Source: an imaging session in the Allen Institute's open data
# Slow to meet a new picture, quick to meet it again: six somatostatin cells in mouse visual cortex

Many visual neurons respond best when something changes. The six inhibitory cells described here were at their slowest then. When one picture replaced another, they took about 26 ms longer to reach half their peak than when the same picture came round again. A single showing removed the lag. If their output follows their calcium, their inhibition is weighted later for a changed picture than for a repeated one.

In most other respects the cells were individuals. Each had its own favourite pictures. Repetition strengthened one and weakened another. A slow walk more than doubled the visual response of one cell. A cell that seemed modest for an hour responded eleven times more strongly to one moment of a film. All of this comes from one session in one mouse, so it shows what such cells can do, not how commonly they do it.

## The circuit and the experiment

Other work has established the basic wiring. Somatostatin (Sst) cells inhibit the dendrites of pyramidal neurons, the main excitatory cells of cortex. They are driven by those same neurons through synapses that strengthen during a burst of spikes, so they supply delayed feedback to sustained activity (Obermayer et al., 2018, Nature Communications). They are themselves inhibited by another class of interneuron, the VIP cells.

The six cells, called A to F here, lay 275 µm deep in primary visual cortex, roughly the lower part of layer 2/3. They made the calcium indicator GCaMP6f and were imaged 31 times a second. A response below means the rise in fluorescence after a picture, as a percentage of resting fluorescence. It is an indirect measure of firing, and its size also depends on how well a cell is in focus.

The mouse, a 162-day-old male, watched one of eight natural pictures flash for 250 ms every 750 ms. After ten or more flashes the picture changed, and a prompt lick earned water. Occasionally a flash was left out. The mouse had been trained on other pictures and had met this set in only two earlier sessions. Five minutes of grey screen came before and after the hour-long task, and ten passes of a 30-second film ended the session.

The mouse was an impulsive performer. For the first 46 minutes it caught 72% of changes, but also licked at 8 of 17 sham changes. After that it caught only 14%. It mostly sat still, and walked during 12% of flashes at a typical 3 cm/s.

## Each cell has its own pictures

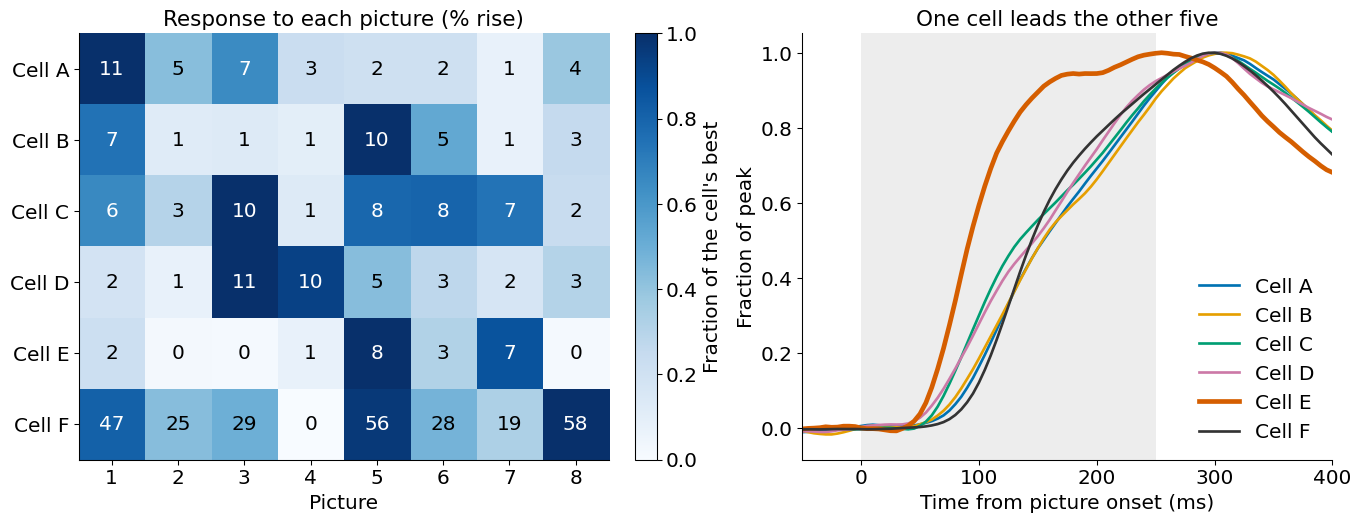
*Left: mean response to each picture. Right: time course for each cell's preferred pictures, those giving at least half its best response. Grey marks the flash.*

All six cells responded to the pictures, and all were selective. Five had only two or three preferred pictures, and cell C had five. Cell F, with by far the largest signal, rose by 19–58% for seven pictures and not at all for the remaining one. That same picture was one of cell D's two favourites. Preferences held between the first and second half of the task, with correlations of 0.78–0.96, while the preferences of different cells correlated by only 0.12 on average.

Together, the six cells identified the picture on 58% of single held-out flashes. Chance is 12.5%, and shuffled labels never exceeded 16%. Stray light from the surrounding tissue also carried picture information, but each cell's best response was 4 to 21 times larger than that background. Removing the background much more aggressively left accuracy at 57%.

Sst cells in one small patch of cortex therefore do not all report the same average of local activity. Each probably samples its own set of pyramidal neurons. The difference could be as simple as looking at slightly different parts of the screen, since receptive fields were not mapped.

## One cell reaches half its peak about 50 ms before the rest

Five cells reached half their peak 135–155 ms after a preferred picture appeared. They kept climbing throughout the flash and peaked near 300 ms. Cell E reached half its peak at 93 ms and had nearly levelled off well before the picture ended. It led in both halves of the session. It started only 10–35 ms before the others, and gained the rest by finishing its rise sooner.

The picture mattered too: cell B took 129 ms for one and 191 ms for another. For both of these pictures cell E came first, at 79 and 93 ms, but it took about 200 ms for a third that drove it only weakly.

Calcium accumulates, so steady firing through the flash would be enough to give the slow climb. Cell E behaves more like a cell whose input is strong at first and then fades. It may be a different Sst subtype, or a fast-spiking cell labelled by mistake. This mouse line is known to label a few of those, about 3% of labelled cells in this layer and area (Hu et al., 2013, Frontiers in Neural Circuits). Calcium alone cannot settle its identity.

## A changed picture shifts the cells' activity later

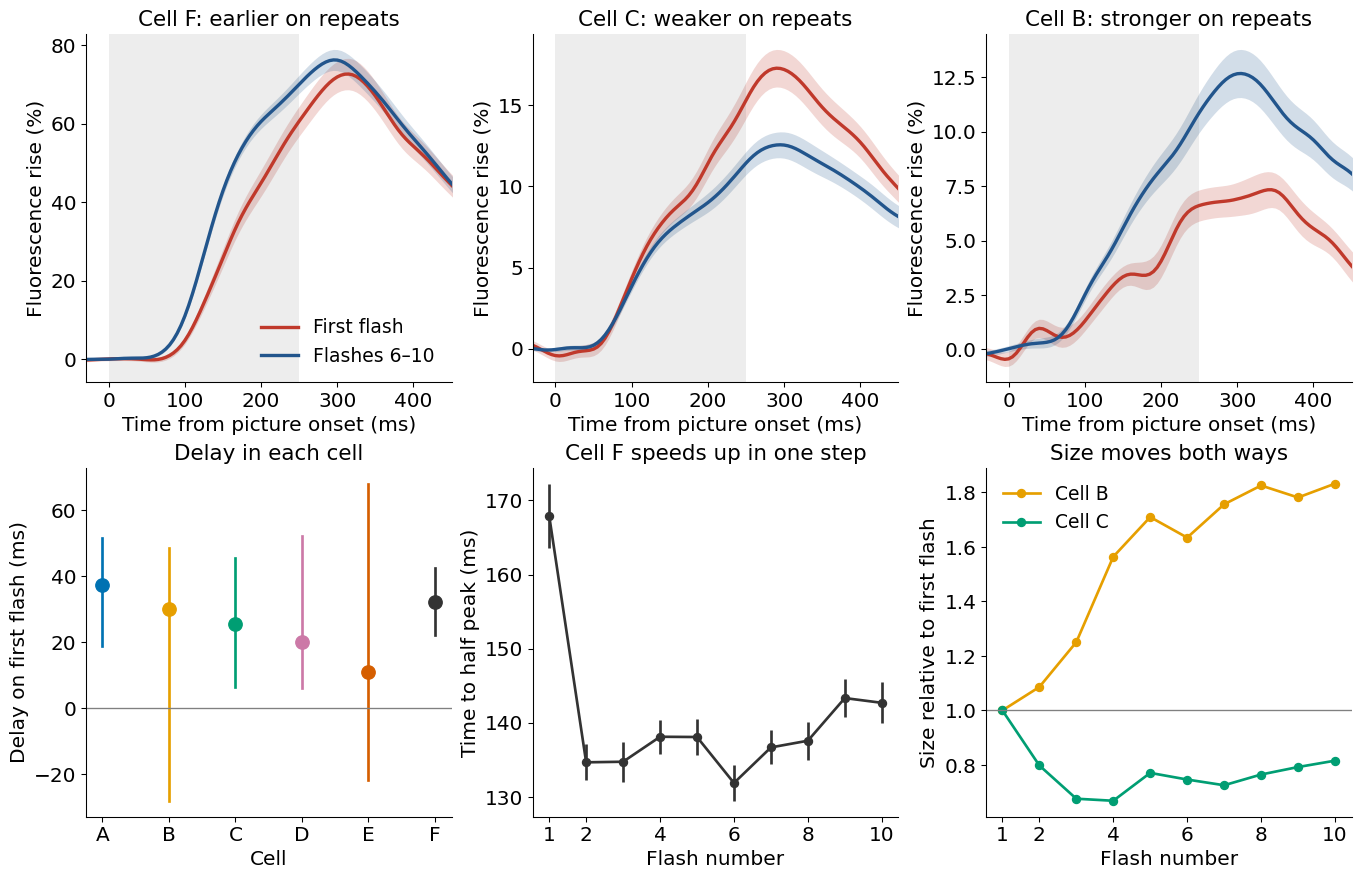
*Top: responses to the first flash of a preferred picture and to later flashes, with the fading tail of the previous response removed. Bottom: the extra time to half peak on the first flash (95% intervals), and how timing and size develop over flashes, pooling caught and missed changes. Bands and other bars are standard errors.*

On the first flash after a change, the cells reached half their peak 26 ms later than on flashes six to ten of the same pictures (95% interval 12–40 ms). Randomly chosen repeats never gave a lag above 14 ms in 300 tries. All six cells shifted in the same direction, by 11–37 ms, although the shift was individually secure in only four. It appeared in 19 of the 21 pairings of cell and picture that gave a sizeable response.

Cell F showed it most cleanly. Across its seven effective pictures it took 168 ms on the first flash, 135 ms on the second, and 132–143 ms on the next eight. Between 100 and 170 ms its first-flash response was only 62% of its repeat response. By the peak it had caught up, to 98%.

The lag did not arise in the same way everywhere. Only cell F, and perhaps D, started later. Cells A and C began their rise about as usual, then added extra activity late in the first flash. Averaged over all eight pictures, early activity after a change was weaker in B and F, stronger in C and unchanged in the rest. What the cells shared was a shift of weight towards the end of the flash. Cell C's punctual start also argues against the screen simply drawing changed pictures late.

Behaviour did not explain the lag. It was 26 ms when the mouse caught the change, 27 ms when it missed, and 22 ms when it sat still. A more serious rival is leftover calcium, which could make the indicator respond faster on a repeat. But cell F was equally fast on repeats that began from low and from high fluorescence, at 137 and 138 ms. On first flashes it stayed slow, at 160 ms, even when fluorescence began high.

When the outgoing picture was the one that left cell F silent, the cell took 213 ms to answer the new one. Its calcium was lowest then, so the indicator may contribute. After every other picture, favourite or not, it took about 160–170 ms. After an omitted flash it took 150 ms, between its repeat and first-flash times.

One explanation is that each flash primes the synapses it uses, so that the same inputs bring the Sst cell to threshold sooner next time. A new picture would use partly unprimed synapses. This would need a trace that survives at least half a second of grey screen. Alternatively, a change may briefly excite VIP cells, which then hold Sst cells back. VIP cells are known to be driven by novel pictures in this task (Garrett et al., 2020, eLife). Both explanations are guesses here, as is the idea that the lag helps pyramidal neurons signal a change.

## Repetition weakens one cell and strengthens another

While timing moved one way, size moved both ways. By flashes six to ten, cell C had fallen to 0.77 of its first response (interval 0.67–0.89). Cell B had grown to 1.7 times its first response (1.4–2.2). Both trends remained, at 0.83 and 1.6, when the mouse missed the change, so neither needed a reward. Rewards did distort their course, because both cells dimmed during flashes two to four as the mouse drank. After misses, cell C eased down over two repeats and cell B was fully grown by the fourth flash, about two seconds in.

The other four were less clear. Cell D seemed to grow and cell A to shrink, but each result depended on how the tail of the previous response was treated. Cells E and F changed little.

Opposite kinds of adaptation are known among Sst cells. During sustained high-contrast stimulation, 68% weakened and 32% strengthened in one study (Heintz et al., 2022, Nature Communications). Here both kinds sat in the same patch and carried their history across blank gaps. Cell C may inherit the fatigue of its pyramidal inputs, while in cell B synaptic strengthening may outweigh that fatigue. Cell B's growth took about three repeats and the speeding up took one, which hints at separate processes.

## A slow walk amplifies vision in three cells

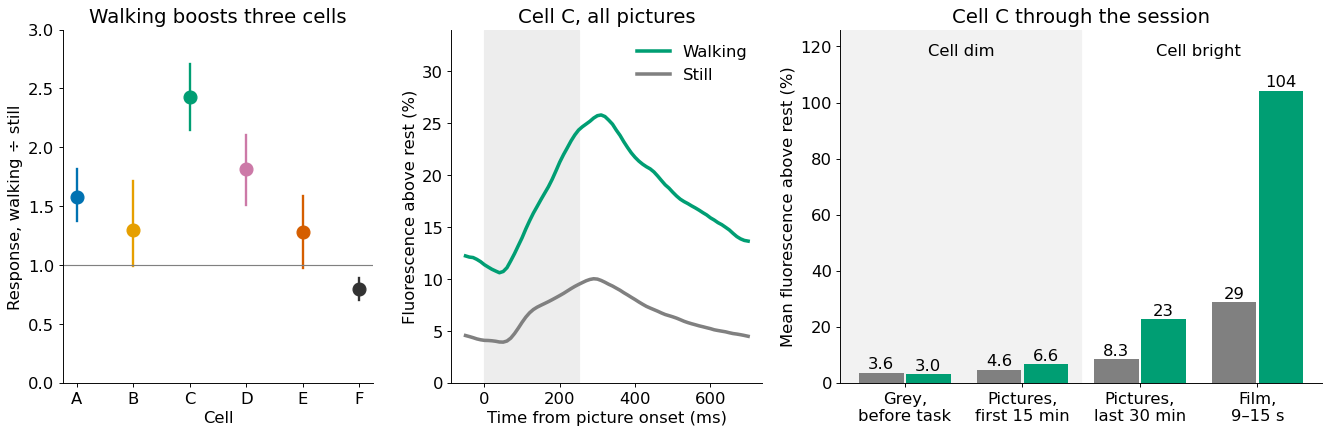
*Left: the effect of walking on responses to the same pictures, with 95% intervals. Middle and right: cell C while the mouse walked (green) or sat still (grey). The cell brightened during the session, so early and late bars are not directly comparable.*

Walking multiplied the response of cell C by 2.4, cell D by 1.8 and cell A by 1.6. These effects exceeded those obtained by sliding the walking record out of register, and they appeared in both halves of the task. Cell C's activity rose at 40 of 42 starts of walking, typically within the first second. In its favourite stretch of film it went from 29% on six still passes to 104% on four walking passes. Cells B and E showed uncertain gains of about 1.3.

Cell F went the other way, to 0.8. That suppression is fragile. It shrank to about 0.9 once gaze, pupil, licking, brain movement and time in the session were allowed for, and it was absent during the film. Under the same allowances cells C, D and A kept gains of 2.0, 1.6 and 1.5.

During 73 seconds of walking in front of the grey screen, no cell's mean level rose appreciably. The brain shifted about as much then as during walking in the task, so tissue movement is an unlikely cause of the gains. The test is weak for cell C, however. Nearly all of this walking came before the task, when the cell was dim. Even with pictures, walking lifted its mean level by only 2 percentage points in the first quarter of an hour, against 14 in the last half hour.

The pupil was 22% wider during walking, but pupil fluctuations in the still mouse had little effect. Responses with a wide pupil were 0.80–1.15 times those with a narrow one. Unrewarded licking, in contrast, came with responses about 1.5 times larger in cells A and C. These cells seem to follow action more closely than mild arousal.

The gains agree with reports that locomotion raises Sst activity during visual stimulation but not in darkness (Pakan et al., 2016, eLife; Dipoppa et al., 2018, Neuron). Dipoppa and colleagues also found a rise on a grey screen, which these brief, slow walks did not produce. Walking probably strengthens the visual drive arriving from pyramidal neurons. Acetylcholine, which can depolarise Sst cells directly (Obermayer et al., 2018), may also bring some of them closer to threshold.

## The film reveals a range that the task never used

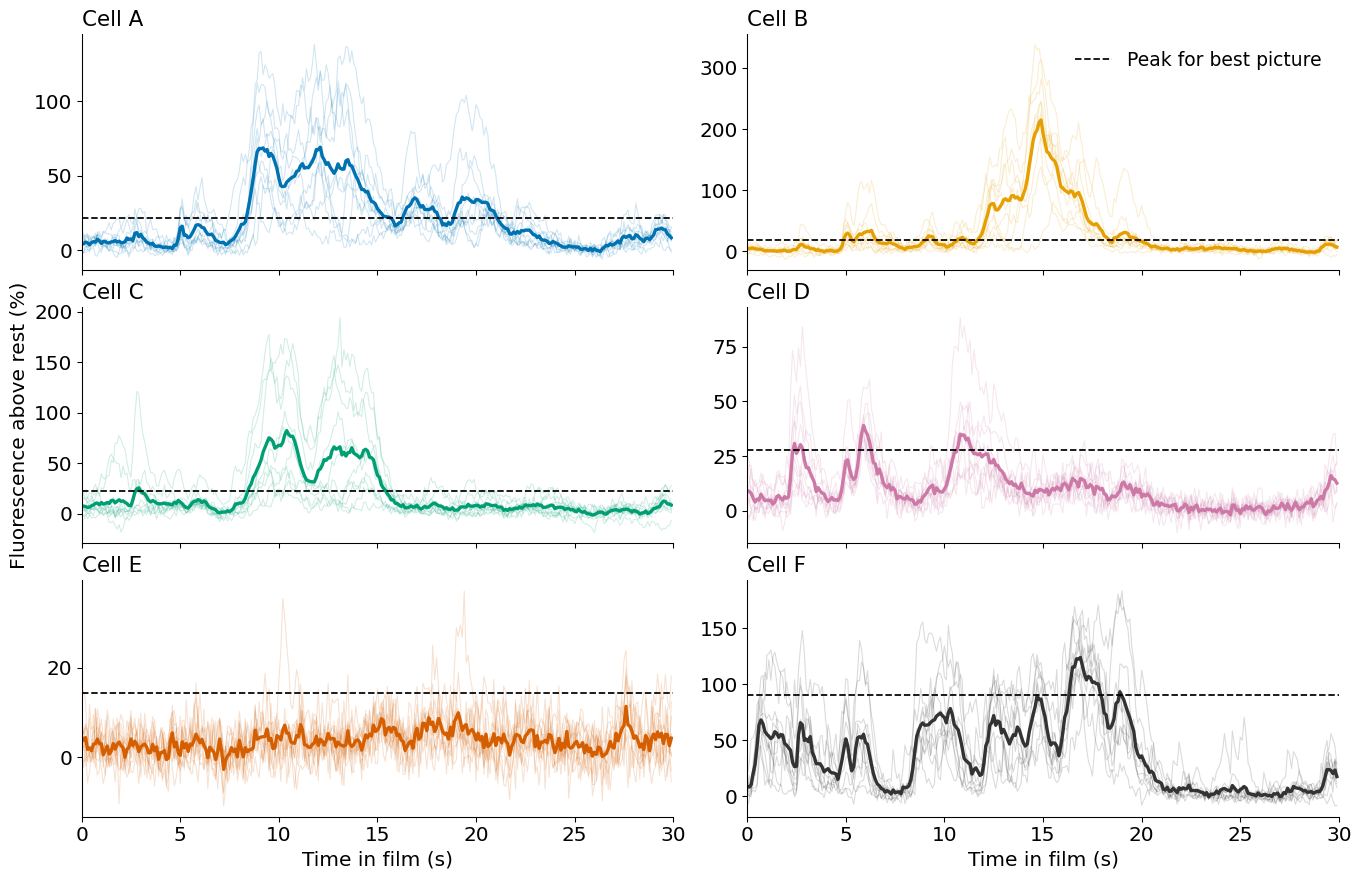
*Ten passes of the film (thin lines) and their mean (thick). The dashed line is the peak of the cell's mean response to its best picture. Vertical scales differ.*

Cell B peaked at 19% above rest for its best picture, and at 20% late in the task. About 15 seconds into the film it reached 215%, eleven times as much, and stayed above half that height for less than two seconds. Its peak fell within half a second of the same moment on eight of ten passes. It needed no walking, reaching 207% on the still passes.

Cells A and C reached 3.2 and 3.7 times their best picture response, or 2.4 and 2.0 times on still passes. Cells D and F reached 1.4 times. These five cells repeated their patterns well, with correlations of 0.64–0.78 between passes. Apart from A and C they favoured different moments, but all fell nearly silent from 22 to 29 seconds.

Cell E, the early responder, was again the exception. Its mean level during the film, 3.6%, was about the same as on grey, and its passes correlated by only 0.11. The flashed pictures drove it far more dependably than this film did.

Calcium accumulates during sustained firing, which could by itself produce about a twofold advantage over a brief flash. Only cell B goes far beyond that, and the indicator may exaggerate its strongest bursts. A plausible reading is that the cell which builds up over repeated flashes also builds up under continuous input, while the onset cell does neither. Cell B might instead just favour a particular movement in that scene. Either way, its modest responses in the task were a poor guide to its range.

## The cells fluctuate largely on their own

Responses to the same picture varied from flash to flash, and little of that variation was shared. The mean correlation between cells was 0.15, with a range of 0.02–0.30 and a chance limit near 0.05. Allowing for walking, pupil, gaze, licking, brain movement and slow drift lowered it only to 0.13. The strongest common pattern then held 28% of the variation, against 17% for six independent cells. No tight group stood out.

Pairs with similar picture preferences tended to share more (correlation 0.4 across the 15 pairs, or about 0.6 after those allowances). So did closer pairs, though less after the allowances. Partly shared pyramidal inputs could link preferences and fluctuations, but a single fluctuating gain on all six cells would give a similar trend. Fifteen overlapping pairs cannot separate these accounts.

## The cells neither signal omissions nor predict the choice

No cell responded to the 165 omitted flashes. Fluorescence sank to within about 2% of rest, and the returning picture caused no large rebound. VIP cells, by contrast, are known to ramp up through such gaps, especially with familiar pictures (Garrett et al., 2020).

Nor did the size of the cells' responses predict whether the mouse would catch a change. Over 114 changes in the active period, they separated hits from misses with a score of 0.51, where 0.5 is chance. Six cells and an impulsive mouse could easily hide a small effect. Clear differences came only afterwards. As the mouse drank, cells B and C lay 3 and 7 percentage points lower than after a miss, and cell A 3 points higher, possibly because drinking shifts the focus.

When the mouse largely gave up, responses fell by only 11–27% from the preceding quarter of an hour. These cells did not need the task in order to respond.

## What this adds up to

In this patch of cortex, the picture determined which Sst cells were active, the previous flash influenced how soon, and movement influenced how strongly. The simplest account is feedback inhibition, with each cell drawing on its own pool of pyramidal neurons through synapses that retain a brief history. Neither those neurons nor the inhibition they received was recorded.

The focal plane also appears to have drifted. Resting brightness changed by −15% to +45% across cells, and cells B and C ended up standing out four times more from their background. Slow trends over the hour therefore cannot be read as learning. The first-flash lag rests on flashes only seconds apart and is safe from that drift. It makes a testable prediction: Sst inhibition of pyramidal dendrites should be weighted later in the flash for a changed picture than for a repeated one, without necessarily starting later.

